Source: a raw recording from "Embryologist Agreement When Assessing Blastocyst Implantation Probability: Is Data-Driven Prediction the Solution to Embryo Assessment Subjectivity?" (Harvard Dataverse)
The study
The deposit holds 143 time-lapse recordings, each of one human IVF embryo. Its spreadsheets show that embryologists and a model graded the videos for implantation probability, and that three embryologists also gave morphology scores. There are no treatment or control groups.

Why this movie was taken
It is one recording of the collection, made so that embryo assessments could be compared; it was not chosen for a particular event. One living embryo lies in a round culture microwell of a time-lapse incubator (EmbryoScope-type, inferred). Grey is label-free transmitted light at one focal plane, with no fluorescent marker; the large ring is the well wall. There are 474 frames, about 15 min apart, from 0.7 to 119.0 h on the instrument's clock (zero inferred to be insemination): frame 100 = 25.5 h, 200 = 50.5 h, 300 = 75.4 h, 400 = 100.5 h. Pixel size, insemination method and culture conditions are unknown; no stimulus or treatment is recorded. Frames were resampled to even steps (an occasional repeat), shrunk from compressed video and not registered; corner labels are blanked. A later part with no embryo in view was cut. Abrupt whole-field changes of position, focus or brightness are probably instrumental.

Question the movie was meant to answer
How does this embryo's appearance change over the recording, and when, as a basis for grading it?

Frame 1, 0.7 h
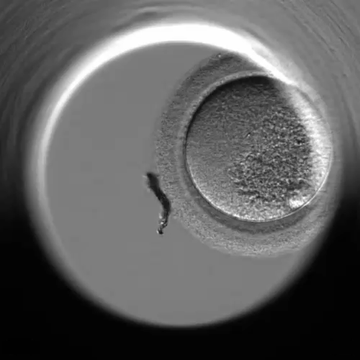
The system is a single human egg shortly after the inferred time of insemination, enclosed in its zona pellucida, the thick glycoprotein coat that will hold the dividing cells together. In human eggs generally, the fertilizing sperm triggers calcium oscillations that release cortical granules, harden the zona and complete meiosis II, extruding a second polar body. Two pronuclei then form and meet, and the first division follows at roughly a day. Early cleavages run largely on maternal RNA, protein and mitochondria; major embryonic genome activation comes around the four- to eight-cell stage, before compaction and blastocyst formation. The recording follows whether, when and how evenly this embryo passes these steps, the basis for grading it.

Now it is one round, uncleaved cell that nearly fills the zona, leaving little perivitelline space. No pronuclei are visible, as expected this early, so fertilization cannot yet be confirmed. A small refractile body at the egg's margin, close to the well wall, is probably the first polar body, though one focal plane cannot prove it. The cytoplasm is uneven: a coarse, granular region lies toward one side, with finer cytoplasm beside it, probably reflecting clustered organelles and inclusions, though a single focal plane may exaggerate this. The absence of surrounding cumulus cells shows the egg was stripped before imaging, which at this time suggests sperm injection but does not prove it.

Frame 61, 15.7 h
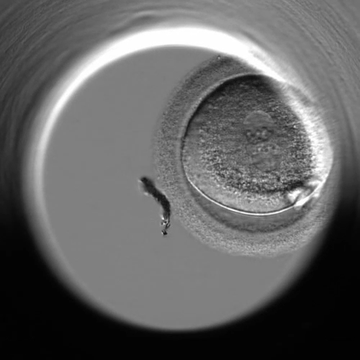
The egg has been fertilized and is now a zygote with two pronuclei, most likely one maternal and one paternal. A bright body pushes out at the egg's margin between 2.7 and 3.2 h, and by about 8 h it has rounded and lies against another body that was at the margin from the start. These are probably the second and first polar bodies, the newer one marking the end of meiosis II. One pronucleus is faint at 7.2 h and clear by 8.2 h; a second emerges from about 9.5 h, nearer the polar bodies. In human zygotes the paternal pronucleus usually appears first and the maternal one forms closer to the second polar body [PMC11989818], which would fit this order. By 15.7 h the two lie pressed together and larger, with nucleolar precursor bodies gathered on both sides of their shared border. In human and bovine zygotes, dynein and microtubules draw pronuclei together and cluster chromatin with these bodies at the interface, helping the two genomes unite. DNA replication is probably under way, but cannot be seen here.

The coarse cytoplasm, first massed to one side, now curves around the pronuclei and leaves a clearer cortical rim, probably through microtubule-driven organelle transport. The cell has also drawn slightly away from the zona, widening the perivitelline space.

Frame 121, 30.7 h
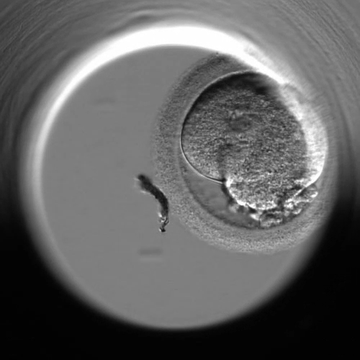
The zygote has gone through its first mitosis and is now a cleaved embryo. The two pronuclei stay paired until 24.7 h, with several nucleolar precursor bodies lined up on each side of the shared border. By about 24 h the granular cytoplasm has spread almost to the cortex, erasing the clear rim, and by 25.0 h both pronuclear envelopes have broken down. This order fits mitotic entry with cytoskeletal reorganization. The spindle and chromosomes are not resolved.

Cleavage begins abruptly between 27.2 and 27.4 h, about 2.5 h after envelope breakdown, presumably through an actomyosin ring. The two boundaries at 28.2 h could be the overlapping edges of two blastomeres or enclose a third cell. By 30.7 h two large overlapping blastomeres are the simplest reading, and a faint round body in one may be a re-formed nucleus.

The blastomeres have also shifted, opening a pocket of perivitelline space. From about 28.5 h the cortex of one blastomere ruffles, and by 29.5 h small fragments line it beside the presumed polar bodies, probably cytoplasm pinched off by unstable cortex after division; fragmentation counts in grading.

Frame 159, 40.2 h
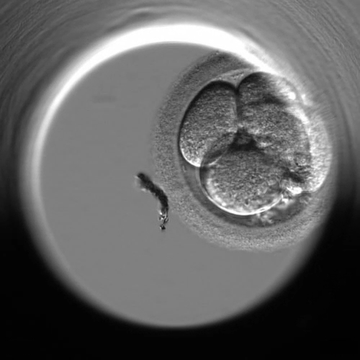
The embryo stays at the two-cell stage for most of this interval, then enters its second round of cleavage. Through 38.7 h only two outlines persist, which weakens the third-cell alternative raised at 28.2 h. The blastomeres slide further over one another, and the presumed nucleus in one fades from view after about 33 h, through a focus shift, envelope breakdown or cover by its neighbour's edge. By 38.7 h both cells have rounder, smoother contours, probably mitotic rounding as cortical actomyosin tension rises.

One cell's outline dents at 39.4 h, and by 39.7 h furrows cut into both cells within the same 15 min. By 40.2 h three blastomeres are clear, and a dark boundary on the side against the well wall suggests a fourth, so the two cells probably divided almost together, though overlap leaves this uncertain. The gap of about 12 h since first cleavage would allow a full cell cycle with DNA replication. The new cells meet around a central cleft holding a small body, possibly a fragment; fragments also remain peripherally, but I cannot tell whether any were reabsorbed.

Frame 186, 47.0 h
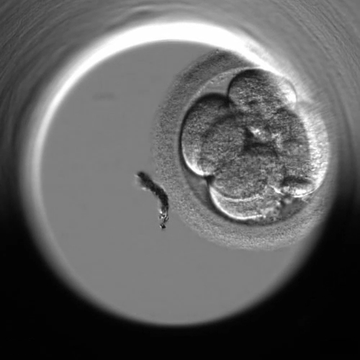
The embryo finishes its second cleavage round and its daughter blastomeres then repack inside the zona. The fast phase comes first: by 41.2 h the upper blastomere is clearly separate from the one against the well wall, supporting the suspected fourth cell. The left blastomere is briefly dented, and its neighbours press together across the central cleft. By 42.5 h these contours are rounder and the cleft begins to reopen, probably as cortical actomyosin and cell adhesion settle after cytokinesis.

Slower change follows. The lower outline is double at 40.5 to 40.9 h, single from about 41.2 to 43.2 h, then double again from about 44.2 h, and a curved boundary also becomes clear within the left outline. An outline that comes, goes and returns fits overlapping cells sliding past one another better than new division, and I see no distinct new furrow. However, the outlines could also represent five or six cells. Extra division within a few hours would leave little time for DNA replication, suggesting irregular cleavage, so the exact count matters for grading. No nuclei are resolved, and peripheral fragments persist.

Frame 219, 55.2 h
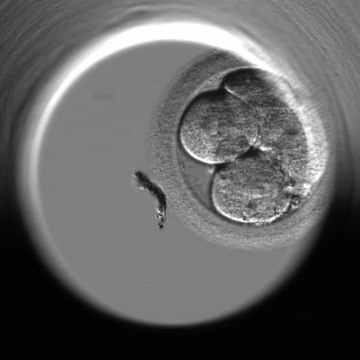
The embryo rearranges its blastomeres, and some apparent cell boundaries disappear rather than multiply. Packing changes little until 51.9 h, then shifts in a single step: by 52.2 h the inner outline on the left has moved and the lower one has become more circular, and by 53.0 h both are gone, leaving one broad contour on each side. Stacked cells sliding into a flatter arrangement is the simplest explanation and weakens the five- or six-cell reading, though a third or fourth cell remains hard to trace against the well wall. Blastomere fusion after incomplete or failed cytokinesis (reverse cleavage, known in other human embryos) could look similar; a small focus change might also hide edges.

The left and lower cells press together at 53.7 h, then become rounder and reopen a perivitelline gap by 55.2 h, so this contact is not compaction. Cortical tension has probably risen, perhaps before mitosis. A faint curved edge within the lower cell from about 54 h suggests another cell still overlaps it. A new oblique line near the upper cell may be a furrow or an overlapping edge. No nuclei are resolved, and peripheral fragments persist.

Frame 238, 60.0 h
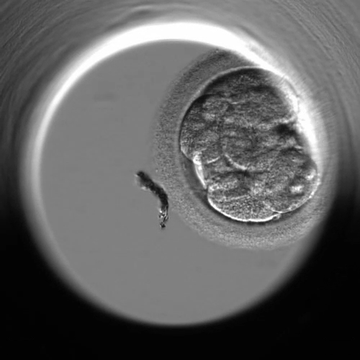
The embryo goes through its third round of cleavage, probably moving from about four cells to roughly eight. Little changes until 56.0 h. By 56.2 h the lower blastomere has narrowed with smaller overlapping cells above it, and by 56.7 h a furrow indents the left blastomere. Around 56.5 h a clear, smooth dome without granules swells from the left cell into the perivitelline gap; it is gone by 57.2 h, probably a bleb raised by cortical pressure during cytokinesis. The blastomere against the well wall lags: it is large and round until 58.2 h, probably in mitosis, and boundaries partition its region from 58.5 h. The divisions are therefore clustered over about 2.5 h but not synchronous. About 16 h since the previous round allows a full cell cycle, which favours ordinary four-cell cleavage over the extra-division or fusion readings.

The daughters then slide and flatten together, nearly filling the zona by 60.0 h. Cell boundaries remain, so this closer packing is not clearly compaction. Overlap prevents an exact count, and nuclei are not resolved. Fragments persist at the edge. Major genome activation is expected around this stage in human embryos, but cannot be seen here.

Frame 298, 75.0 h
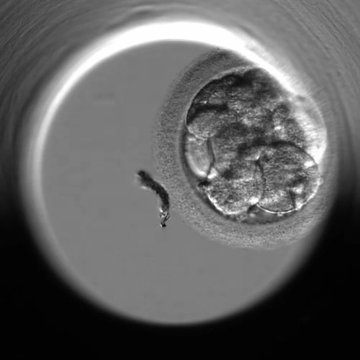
The embryo spends most of this interval in interphase at about the eight-cell stage, then probably begins its fourth cleavage round. Between 60.0 and 65.0 h the blastomeres slide apart at their inner ends and arrange as wedges around a reopened central cleft, confirming that the tight packing at 60.0 h was not compaction. The arrangement then changes little until 71.4 h, apart from one lower blastomere becoming rounder, perhaps from overlap resolving or cortical tension rising.

Change is then abrupt. At 71.7 h, within one 15 min step, a large rounded cell covers the cleft and the upper cells shrink back, and by 75.0 h several smaller outlines occupy the upper half. Roughly 13 to 16 h since the third round would allow DNA replication, so division of some cells is likely, though no complete furrow is caught and repacking contributes. Two large lower cells meet along a sharp border, so division is probably asynchronous and E-cadherin-based compaction has not visibly begun. The clear pocket beneath the zona persists and widens from about 72.2 h; its smooth, rounded outline could be trapped perivitelline fluid or an organelle-poor bleb or fragment.

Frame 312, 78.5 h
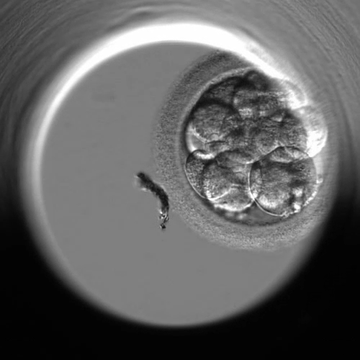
The embryo continues its fourth cleavage round, and the lower blastomeres are now the most active. Until 75.5 h the two large lower cells keep their sharp border. By 75.7 h the left one has drawn inward, leaving fragments in a wider perivitelline gap, and it pushes outward again by 77.2 h. By 78.0 h a smaller round cell stands apart at its outer edge, and by 78.5 h two overlapping outlines occupy its place. Mitotic rounding followed by cytokinesis is the likely sequence, although a previously hidden cell sliding into view could contribute.

The right-hand cell stays large and becomes rounder, so divisions remain asynchronous. An oval within it at 78.0 h may be a nucleus or an overlapping edge. When the perivitelline gap widens at 75.7 to 76.9 h, the clear pocket keeps its own smooth rim against that fluid, so it is probably a membrane-bound, organelle-poor bleb or fragment rather than displaced fluid; it then shrinks as cells move against it. Blastomeres are now more separately outlined, probably because cortical tension exceeds adhesion; compaction has not begun. The embryo probably has more than eight cells, but overlap prevents a count.

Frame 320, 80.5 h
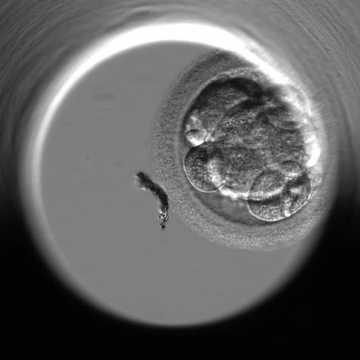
The embryo finishes more of its fourth-round divisions, and a central group of blastomeres then draws together, perhaps the first sign of compaction. The large lower right-hand cell keeps its size until 78.7 h. By 79.2 h a much smaller rounded cell occupies its outer side, with granular cytoplasm beside it, so it has probably divided, although sliding could contribute. A neighbouring cell bulges into the perivitelline space through 79.5 h and has withdrawn by 79.7 h, reopening a gap that holds fragments.

The central boundaries blur from 79.2 h, and by 80.2 h a broad granular mass fills the middle, changing little afterward. E-cadherin adhesion and actomyosin contraction, which drive compaction in mouse and human embryos, would flatten contacts this way, but stacked cells in one focal plane or blastomere fusion could look similar. Rounded cells at the lower edge remain outside the mass, so compaction is at most partial. A small round body, probably a fragment, now sits in the former clear pocket.

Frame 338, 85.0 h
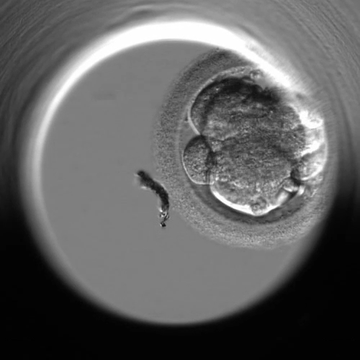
The embryo is now compacting, strengthening the tentative reading at 80.5 h, although not all its cells have joined. The rounded lower cells lose their separate outlines first, flattening onto the central mass by 82.7 h. At the upper edge a notch beside the large left cell opens from about 81.0 h and deepens until about 83.5 h, then becomes shallower as that cell spreads against its neighbours. In human embryos generally, contractile cortical actomyosin drives this flattening while E-cadherin holds the contacts, preparing inner and outer cell positions.

From 82.7 h a smooth, clear crescent swells at the lower edge, widest around 83.4 h; by 84.2 h granular cytoplasm reaches that edge. This sequence resembles a large bleb, lifted membrane that cytoplasm then refills, though a cell sliding into the plane could contribute. A line across the mass also remains, so the cells have not fully merged in outline. The left cell stays rounded outside the mass, and another protrudes near the well wall, so compaction is partial. The small round body is no longer visible by 82.7 h, covered or possibly taken up; other fragments remain.

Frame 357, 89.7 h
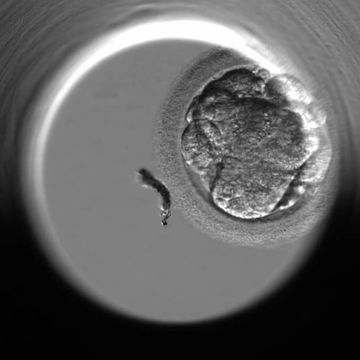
The embryo remains a partly compacted morula: its central mass stays joined while peripheral cells round up, shift and probably divide. Two round, rimmed bodies, about half the diameter of the earlier pronuclei, become visible in the lower part of the mass around 86 h, separated by a cell boundary. They are probably interphase nuclei of neighbouring cells, so the smooth mass still holds distinct cells; vacuoles are a less likely alternative. One stays visible until 89.0 h and is lost by 89.5 h, perhaps through focus or entry into mitosis.

The upper-left cell is set off by a sharp border at 85.7 h, and that border softens by 87.2 h as the cell spreads against the mass. A small rounded body emerges between it and the left cell at 88.2 h, enlarges in outline by 89.0 h, then flattens by 89.7 h. It could be a daughter cell, a cell sliding into view or a large fragment.

The left cell stays round until 89.0 h, then shows two overlapping outlines at 89.7 h. Cytokinesis or a neighbour moving across it would both fit. Roughly 10 to 17 h after the fourth round, a fifth round is plausible; in human embryos, cells can loosen contacts for mitosis and rejoin afterward.

More rounded outlines appear beside the well wall, so those cells also remain incompletely incorporated. Fragments persist in the perivitelline gap, and no blastocoel is visible.

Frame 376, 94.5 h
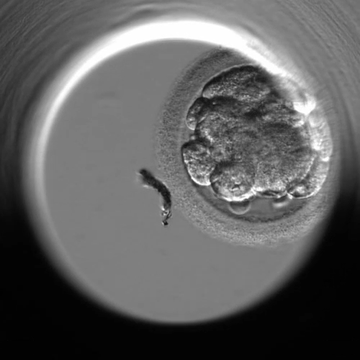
The embryo partly loosens its compacted mass, then draws it together again, still leaving several cells outside. At 90.5 h the centre is one broad granular mass. By 91.2 h grooves divide it into several outlines, so it still contains separate cells, which weakens the fusion alternative. Contacts probably loosened as cells divided or repacked, though no cytokinesis is resolved; about 60% of morulae in one time-lapse series decompacted and recompacted at least once [PMC9883889]. The grooves soften by 92.2 h and the mass is smoother and rounder by 93.0 h, consistent with renewed actomyosin tension and adhesion.

The left cell's double outline is single at 90.5 h, double again from 91.2 to 92.0 h and single by 92.5 h. This alternation favours overlap over the cytokinesis suggested at 89.7 h. That cell, a smaller neighbour and the elongated upper cell remain distinct, so they may be excluded from compaction.

A clear crescent lines the lower edge from 90.2 h, takes on fine granules by 93.2 h and largely disappears as the mass withdraws from the zona by 94.5 h, suggesting a membrane bleb or thin cortex that cytoplasm refilled rather than a blastocoel. A rounded cell now appears beside it, and a small clear vesicle, first seen about 91 h, persists.

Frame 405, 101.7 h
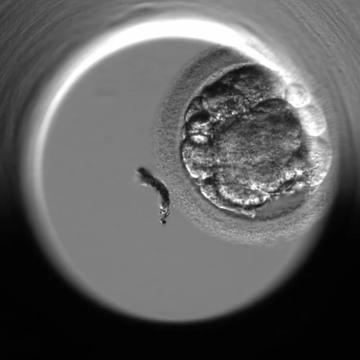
The embryo recompacts into a late morula with a tight core, while cells on its left edge stay outside and multiply. The rounded lower cell loses its separate outline by 95.7 h, joining the mass through renewed adhesion and cortical tension. The mass then changes slowly. The left cell shows two outlines at 97.0 h but one at 98.2 h, so its division is not established. The smaller cell above it is single at 98.2 h and a pair by 99.5 h, and further small rounded bodies appear below by 100 h, so division or fragmentation is likely there.

Change quickens after 99.2 h. By 100.5 h a smooth curved border sets off a broad inner domain and a cellular rim spreads beneath it; by 101.7 h that domain is more sharply bounded and the lower rim reaches the zona. The domain stays granular and shows no clear space, so it is probably a core of tightly adhering cells pulled smooth by cortical tension. In human embryos generally, the outer cells next seal with tight junctions and use Na⁺/K⁺-ATPase-driven ion transport to draw in water and form the blastocoel; a small cavity outside this focal plane cannot be excluded. Rounded cells beside the well wall still appear excluded. The lower clear vesicles fade, perhaps retracted or covered.

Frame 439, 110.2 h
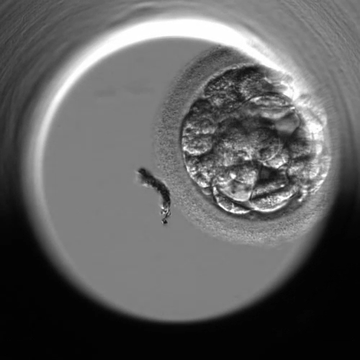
The embryo now begins to cavitate, changing from a compacted morula into an early blastocyst. Its central mass is smoothest and most tightly bounded at about 102 h, becomes more lobed by 104.5 h, and stays granular through 106.4 h. Meanwhile the outlines to its left multiply, from a handful at 101.7 h to a crowded cluster of small rounded bodies by 104.5 h, so excluded cells are dividing, fragmenting or both.

Clear slits appear beneath a thin upper rim from about 107 h. By 108.2 h rounded inner cells separate from flattened cells at the lower edge, by 109.2 h an open space lies between them, and by 110.2 h distinct spaces lie at opposite sides of the mass. The flattened rim is probably early trophectoderm pumping ions inward, with water following; in mouse embryos, such fluid pressure splits cell contacts into small lumens that later merge. The spaces may already connect outside this focal plane. Cells between them could include the inner cell mass, but fate is not visible.

Many rounded cells on the left and beside the well wall remain outside this epithelium, so only part of the embryo is forming the blastocyst. The zona has not visibly thinned, so expansion has not begun.

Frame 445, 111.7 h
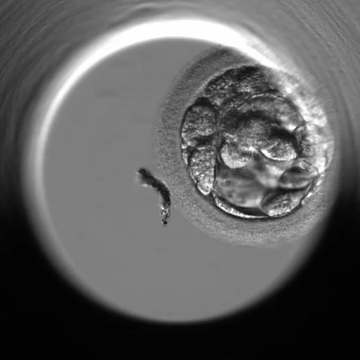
The embryo's blastocoel now grows quickly, turning the slits and pockets of early cavitation into one broad lower cavity. The fast phase runs from 110.5 to 111.2 h: cells at the lower side part, the remaining rim stretches into a thin arc, and the space widens. Growth then slows. Continued ion pumping with water following, plus merging of small lumens, would explain this speed, though cells sliding out of the focal plane may add to it. The mottled area within the cavity is probably flattened trophectoderm seen face-on.

The central cells are left as a cluster, two of them bulging into the cavity; they are candidates for inner cell mass. An elongated cell on the lower rim becomes oval and bulges inward, perhaps rounding for mitosis. The upper clear pocket loses its sharp outline, so it may have merged or been covered.

A smooth border now separates this epithelium from the excluded left cells, one squeezed into a tapered shape against the zona. The zona is not visibly thinner, so the cavity grows mainly by displacing cells.

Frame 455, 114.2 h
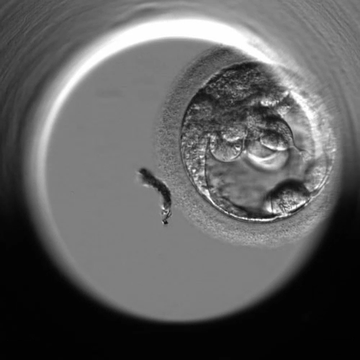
The embryo's blastocoel keeps growing and now presses most of its cells outward against the zona. Clear spaces widen beneath the upper rim by 112.2 h. From about 112.7 h the cavity opens along the side facing the well wall, leaving a thin strand from the inner cluster to that wall, probably a stretched cell contact. Continued ion and water transport, with merging lumens, would explain this. The excluded left cells lose their rounded outlines and flatten into a granular band, closing most of the perivitelline gaps. The embryo is only slightly wider, so expansion is at most beginning.

A smooth, clear crescent shows beneath one inner cell at 112.0 h, swells into a dome by 112.2 h and persists while changing shape. Its rapid growth and lack of granules favour a large membrane bleb or fluid-filled vesicle over a new cell, though an out-of-focus body coming into view could contribute. The lower rim cell rounds into the cavity from 113.7 h; a fine line crosses it at 114.2 h, making division plausible but unproven. The inner cluster remains loose, so a well-formed inner cell mass is not yet evident.

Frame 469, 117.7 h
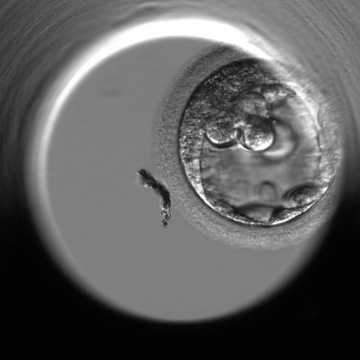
The embryo's blastocoel keeps enlarging and now begins to stretch the zona: the embryo is roughly 5% wider than at 114.2 h and its coat looks slightly thinner along the lower side. Continued trophectoderm ion pumping, with water following, probably raises the pressure.

The rounded lower rim cell stays bulging through 114.7 h, then is flat by 115.5 h, with a sharp boundary beside it. Mitotic rounding, division and daughters respreading would fit, though no complete furrow is seen and relaxation alone is possible.

The strand to the rim beside the well wall thins and is gone by 117.2 h, probably a contact that gave way. The inner cell on that side, now rounded, slides toward its left neighbour between 116.0 and 117.7 h, perhaps pulled by remaining adhesion. These cells are still few and loosely packed, so a cohesive inner cell mass is not evident.

The clear dome does not follow this cell and ends up on its other side, weakening my bleb reading; a separate vesicle or out-of-focus cell now fits better.

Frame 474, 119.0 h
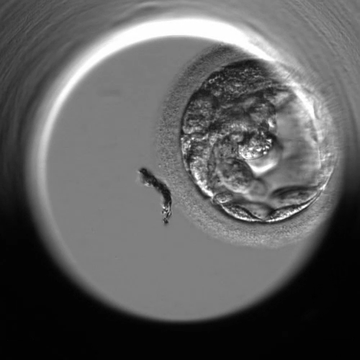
The embryo's early blastocyst contracts and partly loses its cavity at the very end of the recording. Until 118.7 h the cavity stays open, the zona is still being stretched, and the inner cells gather, losing their separate rounded outlines to form a broader cluster, probably through adhesion and cortical tension. A mottled patch, perhaps an inward-moving cell or rim, appears in the lower left of the cavity from 118.5 h. By 119.0 h, in about 15 min, granular cells fill that side, the embryo is a few percent narrower, the zona springs back thicker, and the left cells regain rounded outlines, with small gaps beneath the zona.

Fluid lost through a leaking junction, perhaps with actomyosin contraction, would release pressure this fast; a focus shift may add to the change but would not explain the zona's recoil. A few percent in width is far less than the more than 50% volume loss that one study requires for a collapse, so by that measure this is a contraction [PMC6993169]. The cavity persists beside the well wall. Human blastocysts often re-expand by renewed pumping, but the recording ends first.

The clear dome becomes nearly spherical by 118.5 h, then is squeezed into a wedge, so it is deformable. One inner cell now contains bright granules, possibly vacuoles or early degeneration. A cohesive inner cell mass remains unproven.

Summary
The embryo turns one fertilized egg into a fluid-filled epithelium around inner cells, within the zona. A probable second polar body appears at about 3 h. The first pronucleus is seen from about 7 h and the second from about 9.5 h; they pair by 15.7 h and disappear between 24.7 and 25.0 h. First cleavage begins at 27.4 h. The second round runs from 39.4 to 41.2 h, the third from about 56 to 58.5 h, and a less synchronous fourth probably from 71.7 to about 79 h.

Blastomeres begin to draw together near 80 h, loosen around 91 h and recompact by about 96–102 h, probably through actomyosin tension and E-cadherin adhesion, while several cells stay outside. From about 107 h, clear spaces open beneath a flattened rim, presumably because early trophectoderm pumps ions and water follows. They grow into a broad blastocoel by 111.2 h, and the embryo enlarges about 5% by 117.7 h, slightly thinning the zona. The blastocyst then contracts and partly loses its cavity at 119.0 h, with no recovery recorded. Molecular activity and cell fate are inferred throughout.

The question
The movie answers this partly. It gives the main sequence and approximate times: uncleaved egg (0.7 h), paired pronuclei (15.7 h), two cells (30.7 h), about four (40.2–55.2 h), about eight (60–71 h), partial compaction (80.5–85.0 h), recompaction (95.7–102 h), first clear cavities (107–110.2 h) and an early blastocyst (111.2–119.0 h).

It also shows features relevant to grading: peripheral fragments, asynchronous later divisions, decompaction and incomplete compaction. Partial compaction is common (54% of morulae in one series) but was associated there with poorer blastocyst grades [PMC9883889]. Overlap in one focal plane and the bright well wall make the four-cell count uncertain and prevent exact counts afterward. A cohesive inner cell mass and full expansion are not established, and neither chromosome content nor implantation potential can be read from these images.

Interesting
1. Cells on the left stay outside the compacted mass from about 80–85 h, become more numerous and smaller by 104.5 h, then flatten against the zona as the cavity grows. They could be abnormal cells being excluded, or slow cells that later join. Exclusion is fairly certain, its cause unknown. In donated research embryos, three-dimensional live tracking, junction staining and separate sequencing of excluded and included cells would test this.

2. The egg's coarse cytoplasm lies to one side at 0.7 h, surrounds the pronuclei by 15.7 h and spreads toward the cortex by about 24 h, just before the envelopes break down. This could reflect microtubule-based organelle transport. The redistribution is clear, its mechanism a guess. Labelled mitochondria and endoplasmic reticulum, with microtubule inhibition in research zygotes, would test it.

3. Clear, granule-free domes swell from this embryo's cells several times (56.5 h, 82.7–84 h, 90–93.5 h), and another clear body sits in the cavity from 112.2 h, next to a cell with bright granules at the end. The earlier ones behave like blebs that vanish or refill; the last could be a vesicle, or a swollen or degenerating cell. Their presence is clear, their identity and any link to the granules uncertain. Membrane, DNA and cell-death dyes with confocal imaging would distinguish these.

